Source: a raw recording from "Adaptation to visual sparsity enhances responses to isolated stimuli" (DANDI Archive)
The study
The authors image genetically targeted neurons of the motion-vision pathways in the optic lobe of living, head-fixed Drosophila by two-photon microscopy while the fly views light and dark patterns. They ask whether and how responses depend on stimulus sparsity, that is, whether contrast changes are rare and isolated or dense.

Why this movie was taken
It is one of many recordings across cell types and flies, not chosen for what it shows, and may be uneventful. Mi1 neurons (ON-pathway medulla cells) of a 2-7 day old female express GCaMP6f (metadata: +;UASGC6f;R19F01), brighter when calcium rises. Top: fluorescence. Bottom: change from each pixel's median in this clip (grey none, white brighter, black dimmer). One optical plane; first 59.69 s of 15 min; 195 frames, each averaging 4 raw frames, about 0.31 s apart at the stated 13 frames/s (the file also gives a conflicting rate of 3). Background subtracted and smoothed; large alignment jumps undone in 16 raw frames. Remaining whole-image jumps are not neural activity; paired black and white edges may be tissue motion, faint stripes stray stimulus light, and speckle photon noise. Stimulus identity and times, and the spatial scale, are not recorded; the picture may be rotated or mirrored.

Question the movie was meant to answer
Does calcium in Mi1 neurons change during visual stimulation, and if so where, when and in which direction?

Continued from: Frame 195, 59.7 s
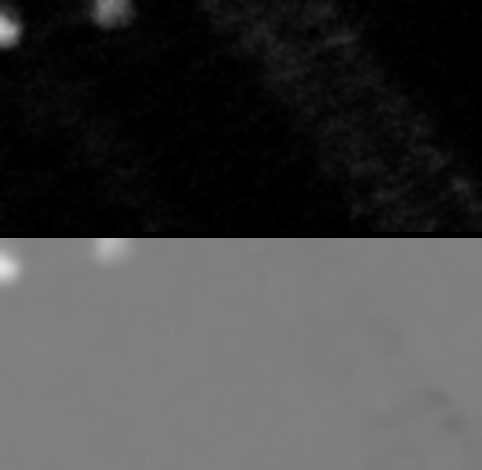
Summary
Mi1 neurons repeat once per medulla column, forming a map of visual space. From other work, light relieves Mi1 of L1's glutamatergic inhibition, so calcium enters and GCaMP6f brightens; other routes contribute, since Mi1 keeps ON responses when the glutamate channel GluClα is removed from it alone (PMC6845231). Mi1 then drives T4.

Here Mi1 calcium rose repeatedly from a low resting level, in two regimes. From 4 to 17 s seven population-wide rises came at an even 2.0 s spacing, near 4.6, 6.5, 8.6, 10.7, 12.7, 14.8 and 16.7 s, the first strongest. After a rest from 18 to 22.5 s, restricted groups took turns: the far end at 23 s, the middle at 26 and 28.9 s, and alternating groups until 59 s. These were mixed with larger, less synchronous rises near 27, 38-40, 46 and 55-58 s. An earlier local response came at 0.9 s. Most rises faded within one or two seconds. Short rests also came around 42-43.5 and 50-51 s.

Both band margins and fibres crossing the gap rose together, suggesting signalling along columns. The deeper strip joined the seven rises and the largest later ones, but barely followed strong middle responses at 28.9 and 48 s. The margins are probably the M1 and M5 arbors and the strip M9/10, inferred from layout alone.

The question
Mi1 calcium clearly changes, and every clear response is an increase. It occurs mainly in the broad band, more weakly in gap fibres and strip. Comparing 20 s with 4.6 and 46.2 s shows the increase across nearly all columns; 23.4 and 28.9 s show restricted groups. No column fell below its resting level; signals slightly below the clip median were simply quiet. A Tm3 recording from another fly in this dataset rises at the same seven times to within 0.1 s, and faint background steps of about a second accompany the rises here. A shared stimulus, most likely wide-field light switching on every 2 s, therefore almost certainly drove them. Calcium peaked within about 0.5 s of each step and was falling before it ended, matching Mi1's known transient ON response. Tissue movement affects some amplitudes, but a shift at 22.2 s raised nothing. The later stimuli remain unknown, so I cannot assign causes to the restricted rises or test the effect of sparsity.

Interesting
1. Middle columns led the streaky end at 38-39 and 55-56 s, and the order reversed around 45 s, when activity passed from streaky to middle to far end within a second. This could reflect moving edges or separate local brightenings. I am confident in the order, since columns outside the alignment fill show it too, and unsure of the cause. Mapping each column's receptive field and aligning to stimulus records would test it.

2. The strip and band are coupled unevenly: middle arbors at 48 s exceeded their 46.2 s level, yet the strip stayed nearly dark. M9/10 arbors may need stronger or wider drive, refocusing during tissue shifts may boost the strip, or the strip may include another cell type. Confidence is moderate in the mismatch, low in the cause. Flashing one column, then wider fields, while imaging both depths would help.

3. Two rounded structures by the strip rose with the seven wide-field rises and decayed about twice as slowly as the band or slower (roughly 1.3-1.7 s against 0.5-0.8 s), yet differed at 38.2 and 55.7 s. They may be large compartments of other labelled neurons: Mi1 cell bodies normally lie beyond the distal medulla, probably the opposite side here. Confidence is good that signals persist, low on identity. Single-cell labelling and volumetric imaging with a calcium-insensitive marker would test identity and motion.

